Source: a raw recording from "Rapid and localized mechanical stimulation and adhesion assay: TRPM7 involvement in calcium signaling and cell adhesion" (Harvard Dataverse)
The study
The authors vibrate the soft gel beside human umbilical vein endothelial cells (HUVECs) with a glass probe and follow intracellular calcium. One series varies the gel coating, to vary adhesion; another compares TRPM7 siRNA with non-targeting siRNA.

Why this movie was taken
It is one of many single-field recordings in the coating series, made to compare calcium across coatings; it was not chosen for what it shows. Here the 20 kPa polyacrylamide gel had no crosslinker or fibronectin (file label NOTREAT, read as the paper's "No Fn"); no siRNA. Left: DIC. Right: same field, YPet/ECFP ratio of the Cameleon FRET sensor (higher = more calcium), log colour scale from blue (<=1.5) through cyan 2.0, green 2.7 and yellow 3.7 to red (>=5). Brightness follows sensor fluorescence; colour in dim areas is unreliable. 40x widefield, 37 C, about 0.4 µm per pixel (inferred). 18 unevenly spaced frames over 347 s: frames 1-5 every 30 s (0-120 s); a pause containing the stimulus; frame 6 at 193 s, frame 7 at 197 s, then every 10 s to 287 s, then 317 and 347 s. The vibration (about 207 Hz) is not filmed; probe position is not logged. Smoothed, background-subtracted; no bleach or drift correction.

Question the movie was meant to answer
Does the calcium ratio differ before and after the vibration in a cell on uncoated gel, and if so where and when?

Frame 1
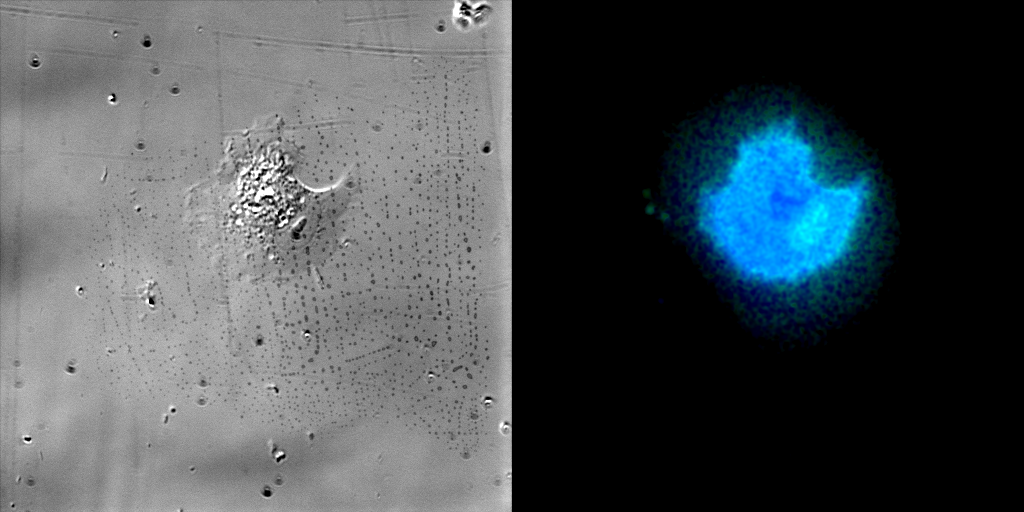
The system is a single human endothelial cell, of the type that lines vessels and turns mechanical force into chemical signals. At rest, endothelial cells keep cytosolic calcium low by pumping it out across the plasma membrane and into the ER. Force can raise it through mechanosensitive entry (TRPM7 is the candidate in this study) or through IP3-driven ER release. Cameleon reports this: calcium binding draws ECFP and YPet together, raising their ratio. Vibrating the gel should load the cell through its adhesions, so leaving out fibronectin tests whether weaker coupling blunts the response.

The cell has nevertheless attached and spread, with a thin, ragged lamella around a thick centre packed with granules and vesicles. Its smooth, concave edge between two anchored points suggests contractile actin under tension, perhaps held by matrix that the cell secreted or by serum proteins.

Cytosolic calcium looks low, with the ratio near 1.7–2 across the body and no focal spike. An oval area behind the concave edge reads slightly higher, possibly the nucleus, while the granular centre reads lowest; organelle autofluorescence or sensor environment could explain such offsets without a calcium gradient. The surrounding dim halo is too weak to interpret. One frame cannot show whether this baseline is steady.

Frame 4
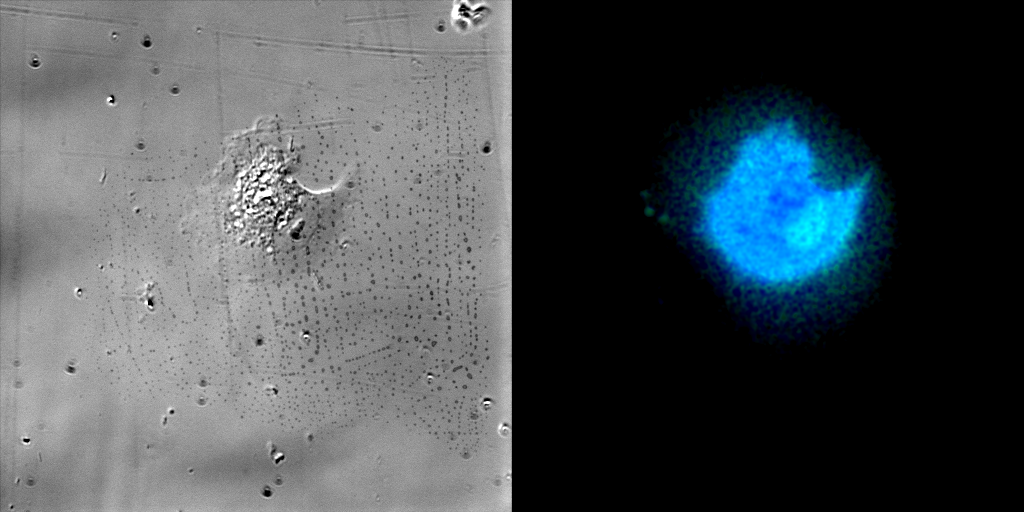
The cell is holding a steady resting calcium level while its edge keeps remodelling. By the recording schedule this is the fourth frame, about 90 s in rather than the labelled 61 s, and still before the vibration. The Cameleon ratio stays low across the body, with no spike or wave. Pumping into the ER and out of the cell probably balances leak, although brief transients could fall between frames. A slight shift to a higher ratio at the outer rim and lower at the concave edge in the third frame then reverses, which fits a small misalignment between channels better than calcium entry.

The oval stays slightly higher and the granular centre lower, favouring a fixed structural offset, such as nucleus versus organelles, over a calcium signal. The thin lamella rearranges its folds, most clearly at the end nearest the granular centre, probably through actin turnover. The concave edge barely moves, so contraction and anchorage appear balanced, even without added fibronectin.

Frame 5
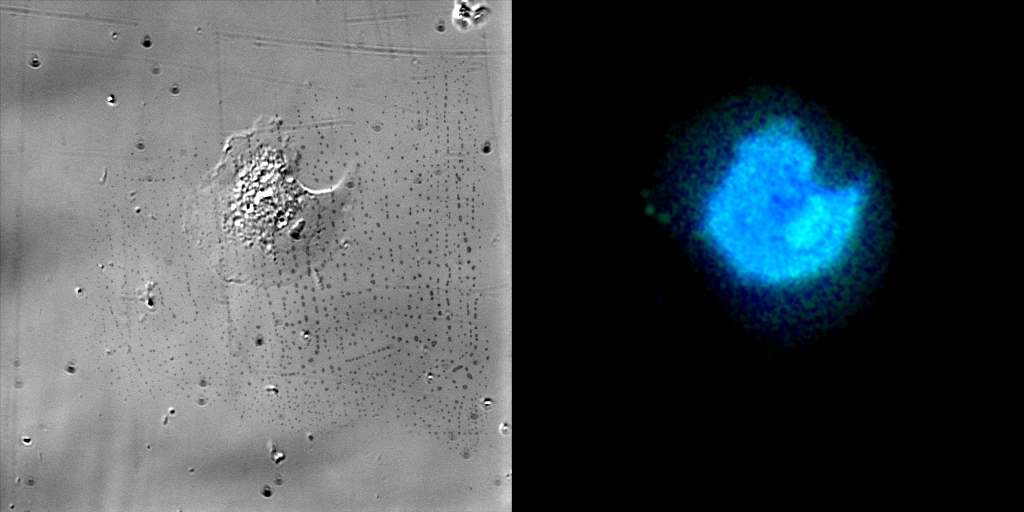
The cell reaches the last frame before the vibration with its calcium still at rest. By the recording schedule this is the fifth frame, about 120 s in rather than the labelled 82 s. The Cameleon ratio stays low across the body, with no sustained rise or spreading wave, so four intervals now give a usable baseline: removal of calcium keeps pace with leak, at least at 30 s sampling. The oval behind the concave edge remains slightly higher and the granular centre slightly lower, as a fixed structural offset would. Small ratio changes at the anchored tip and concave rim are no larger than earlier reversals and do not show local entry.

The lamella now shows a crisper, more continuous margin on the sides away from the concave edge. Ruffling or flattening driven by actin could do this, but a small focus shift would also sharpen it, so I would not call it spreading. The concave edge holds its curve, suggesting its tension and anchorage remain balanced without added fibronectin.

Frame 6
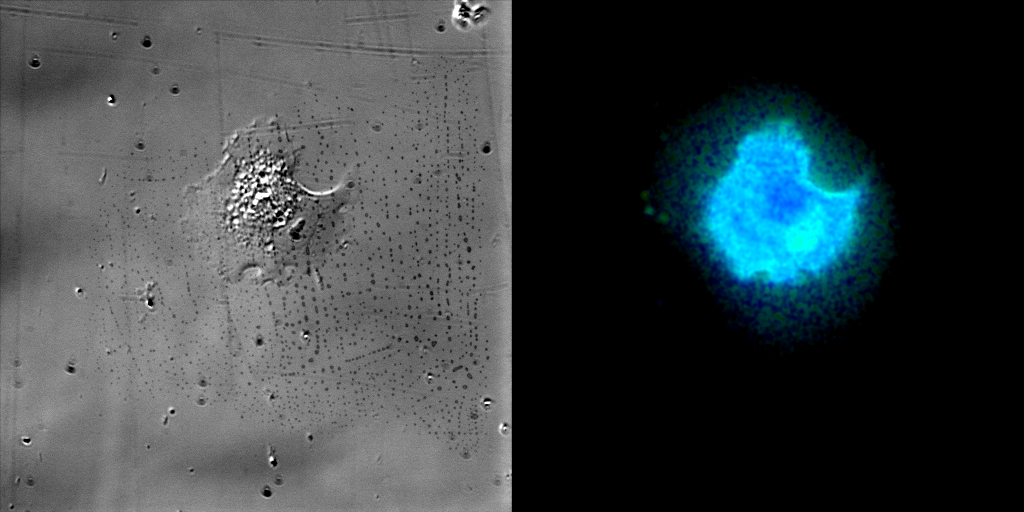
The cell shows a small, uneven calcium-ratio increase in the first frame after the vibration, with no large surge. By the schedule this is 193 s, not the labelled 102 s. The Cameleon ratio rises about 3% across the body, from 1.83 to 1.89, beyond the scatter of the earlier frames. The oval rises in the same proportion, to about 2.0, the granular centre does not change, and the cytoplasm toward the margin opposite the concave edge rises most, about 5%. On that side two loose particles on the gel have moved 3–4 µm while gel-bound marks elsewhere stayed put, so the probe probably worked there. A modest calcium rise on the loaded side could do this. In HUVECs on fibronectin-coated gels such vibration usually raises calcium throughout the cell, through membrane entry followed by ER release (PMC3203865). YPet recovery in the dark or a background error could also lift the ratio, since the faint out-of-focus glow rises too. The 73 s gap could hide a larger peak.

The lamella changes more clearly. The margin opposite the concave edge now has two bowl-shaped folds, about 8 and 4 µm wide, each matching a notch in the sensor signal, so cytoplasm has thinned or withdrawn there. A smaller hollow lies inside the edge beside the anchored tip. Local deformation by the gel or probe, or retraction by actin and myosin, could each explain this; the cell stays attached.

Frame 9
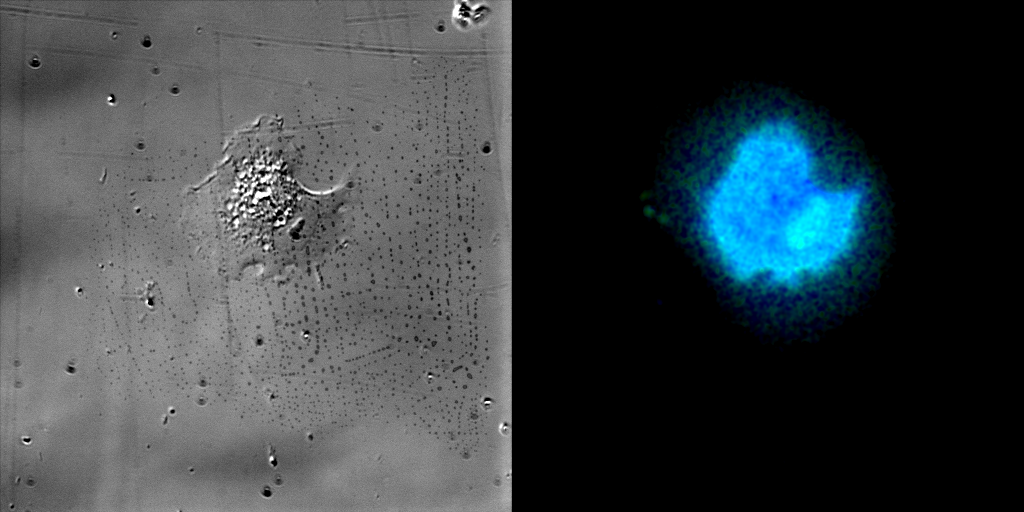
The cell returns close to its resting calcium level within seconds of the first frame after the vibration. By the schedule, this interval is 193 to 217 s, only 24 s. The Cameleon ratio has lost most of its rise by 197 s, when the cytoplasm toward the margin opposite the concave edge is already at baseline, and then hovers about 1% above rest, with no wave or second rise. That fits pumps clearing a small transient into the ER and out of the cell. Dark recovery of YPet during the pause, then renewed bleaching, could give the same rise and fall, although it would not by itself leave the granular centre unchanged.

The oval falls along with the rest of the cell and stays about 6% above it, as it did before the vibration. That is what a fixed nuclear sensor offset would do, and it gives no sign that nuclear calcium clears more slowly. The concave rim goes from higher to lower ratio, probably from channel misalignment rather than local calcium flux.

The lamella keeps remodelling: folds sharpen along its margin beside the granular centre, probably actin ruffles. The notched margin persists and its larger notch loses more sensor signal, so the lamella there is still thinning or withdrawing. The concave edge holds.

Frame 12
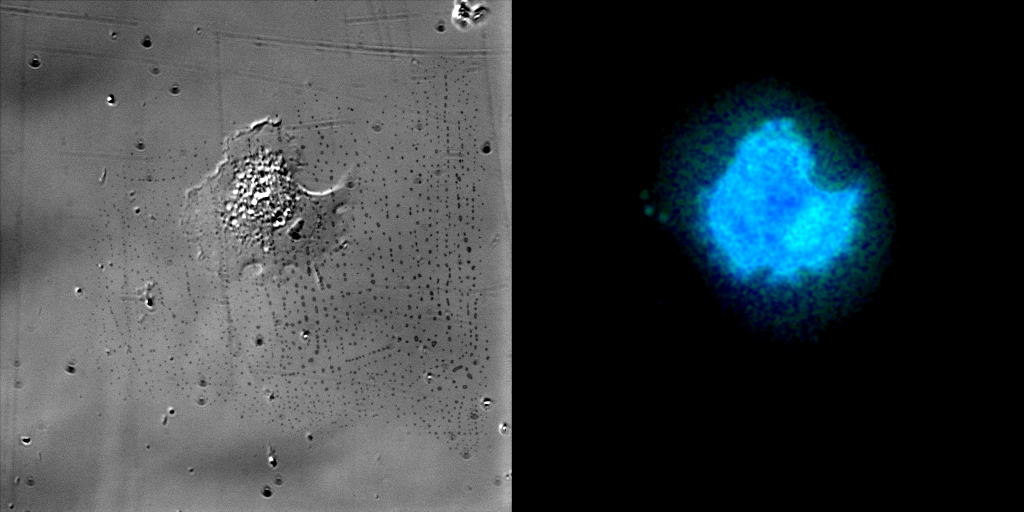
The cell stays near its resting calcium level, with no delayed response over 217 to 247 s by the recording schedule. The Cameleon ratio dips slightly at 227 s, then varies by no more than the usual frame-to-frame flicker, so calcium removal probably still balances leak and release. At 237 s the concave rim and the far end of the lamella read higher while the opposite side reads lower, and this largely reverses by 247 s. That opposed pattern again fits channel misalignment better than calcium entry.

The oval remains about 5% above the rest of the body, within the range seen before the vibration, so a fixed nuclear sensor offset remains the likeliest reading.

The lamella is the more active part: its far margin beyond the granular centre gathers into a thicker, more continuous fold, probably an actin-driven ruffle. On the side opposite the concave edge, the notches lose a little more sensor signal and the margin between them draws back by under 1 µm, a slow local thinning or retraction. The concave edge keeps its curve, so anchorage still withstands its tension.

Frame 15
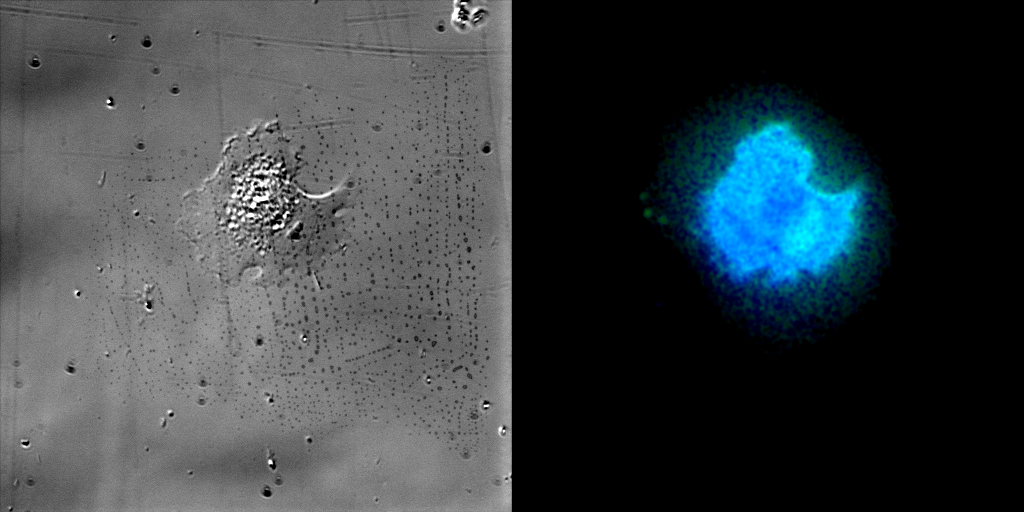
The cell is still at resting calcium over 247 to 277 s by the recording schedule, the last frame here being about 84 s after the first one following the vibration. The Cameleon ratio stays low across the body with no wave or regional surge. The concave rim reads higher at 257 s, less so at 267 s and higher again at 277 s, while the opposite side tends to read lower, as channel misalignment would produce. The oval persists with little change, supporting a fixed offset. The cell thus shows no sustained or delayed response at this sampling, though a peak during the unfilmed gap remains possible.

The lamella is still the active part: the thick fold at its far margin breaks into short, beaded pieces, and the folds beside the granular centre soften. This probably reflects ruffles collapsing as their actin disassembles, although a small focus change could add to the softening. The notched margin opposite the concave edge stops retreating and keeps its notches. The concave edge holds both anchors but has opened slightly, its radius of curvature now about a quarter larger than before the vibration. A modest shift between tension in the edge and contraction of the cell interior could do this without any loss of adhesion.

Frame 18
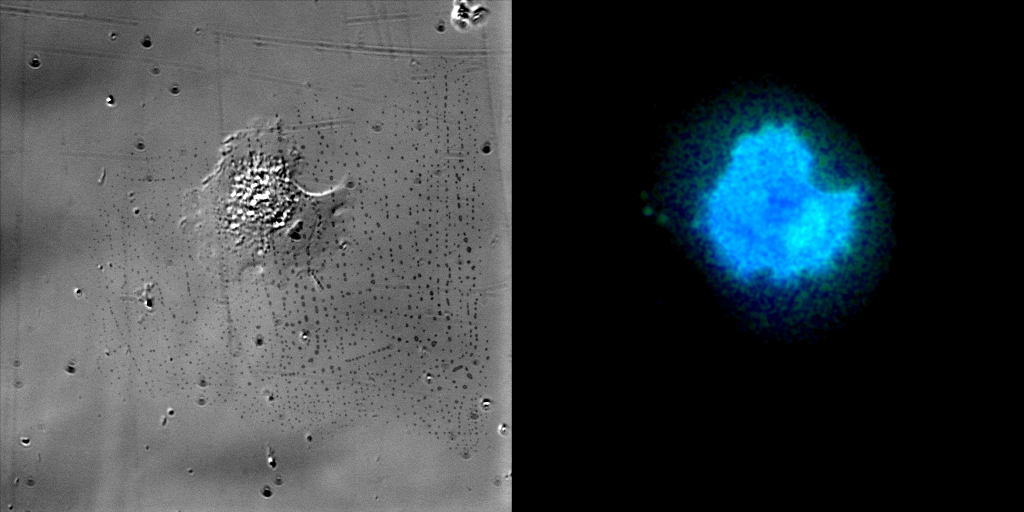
The cell ends the recording at resting calcium, with no late wave or local surge over 277 to 347 s by the recording schedule. The Cameleon ratio is flat across the body at about 1.83, and the oval varies by less than 1%, although frame spacing lengthens from 10 to 30 s. Leak and pumping therefore still balance. YPet does not recover measurably over these longer dark intervals, which weakens, without excluding, dark recovery as the cause of the small rise at 193 s after a longer pause. The concave rim's higher reading at 287 s fades by 317 s, again without spreading inward.

The beaded fold at the far margin merges into a smoother one and then flattens, while the relief of the notched margin opposite the concave edge fades: its smaller fold is nearly gone and the larger one remains, fainter. Actin turnover and partial refilling of the lamella could do this, with some focus change. The concave edge keeps both anchors and its slightly opened curve, with no further change.

For this cell, then, the movie shows at most a brief, small calcium rise and no sustained response. It cannot exclude a larger one during the gap or show that missing fibronectin is the reason.

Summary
Endothelial cells keep cytosolic calcium low by pumping it out and into the ER; force can raise it through membrane channels or ER release, especially where adhesions carry the load. This endothelial cell attached and spread on gel without added fibronectin, and kept a low Cameleon ratio (about 1.82) from 0 to 120 s. At 193 s, the first frame after the vibration, the ratio was about 3% higher across the body and about 5% higher toward the margin opposite the concave edge, while the granular centre did not change. It had mostly fallen back by 197 s and stayed at rest, near 1.83, from 227 to 347 s, with no wave, delayed rise or late drift.

The lamella changed more. Its margin sharpened by 120 s. By 193 s the side opposite the concave edge had two bowl-shaped folds with matching notches in the sensor signal; these deepened until about 247 s and then partly smoothed out. The far margin formed and lost a thick ruffle, probably through actin turnover. The concave edge kept both anchors throughout but opened slightly, its radius growing by about a quarter by 277 s.

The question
Yes, but only slightly and briefly. The body reads 1.89 at 193 s against 1.83 at 120 s, most clearly toward the margin opposite the concave edge, with the oval rising in proportion. Most of the rise is gone by 197 s. Two loose particles on the gel on that side moved 3–4 µm during the gap while marks elsewhere did not, so the probe probably worked there. In two other recordings of this series, one on uncoated gel and one with 5% fibronectin, the post-stimulus rise is also confined to part of the lamella. In two fully coated cells the ratio rose from about 2 to 4 or more across the cell. Earlier work with fibronectin-coated gels likewise found mostly whole-cell responses (PMC3203865).

The small rise here may therefore be the end of a weak, local transient. YPet recovery in the dark or a background error could still contribute: the out-of-focus glow rose too, although 30 s dark intervals left the ratio unchanged. The 73 s gap could hide a larger peak, so onset and origin are unknown, and a few cells cannot show what missing fibronectin does.

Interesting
First, the lamella opposite the concave edge became notched across the gap, on the side where particles on the gel were disturbed. The vibration may have deformed it directly or triggered local retraction without lasting calcium elevation. The change is clear and its place suggestive, its cause uncertain; imaging actin through the stimulus, with the probe position logged and sham-stimulated cells, would test it.

Second, the cell held a smooth, concave edge between two anchors without added fibronectin, and the edge opened slightly after the gap. It may adhere through secreted matrix or serum proteins and bear tension through an actin arc, as cells spanning gaps between adhesive sites do (PMC8391736). I am confident of the persistence, less of the mechanism; fibronectin and vinculin staining, traction measurements and myosin inhibition would test it.

Third, the oval stayed 5–6% above the rest of the body in ratio throughout, and further above the granular centre. A faint curved outline in DIC borders it, so it is probably the nucleus beside packed organelles, with different sensor behaviour or, less likely, higher nuclear calcium. The offset is clear, the identity only probable; a DNA dye, a calcium-insensitive Cameleon and in-cell calibration would separate these.

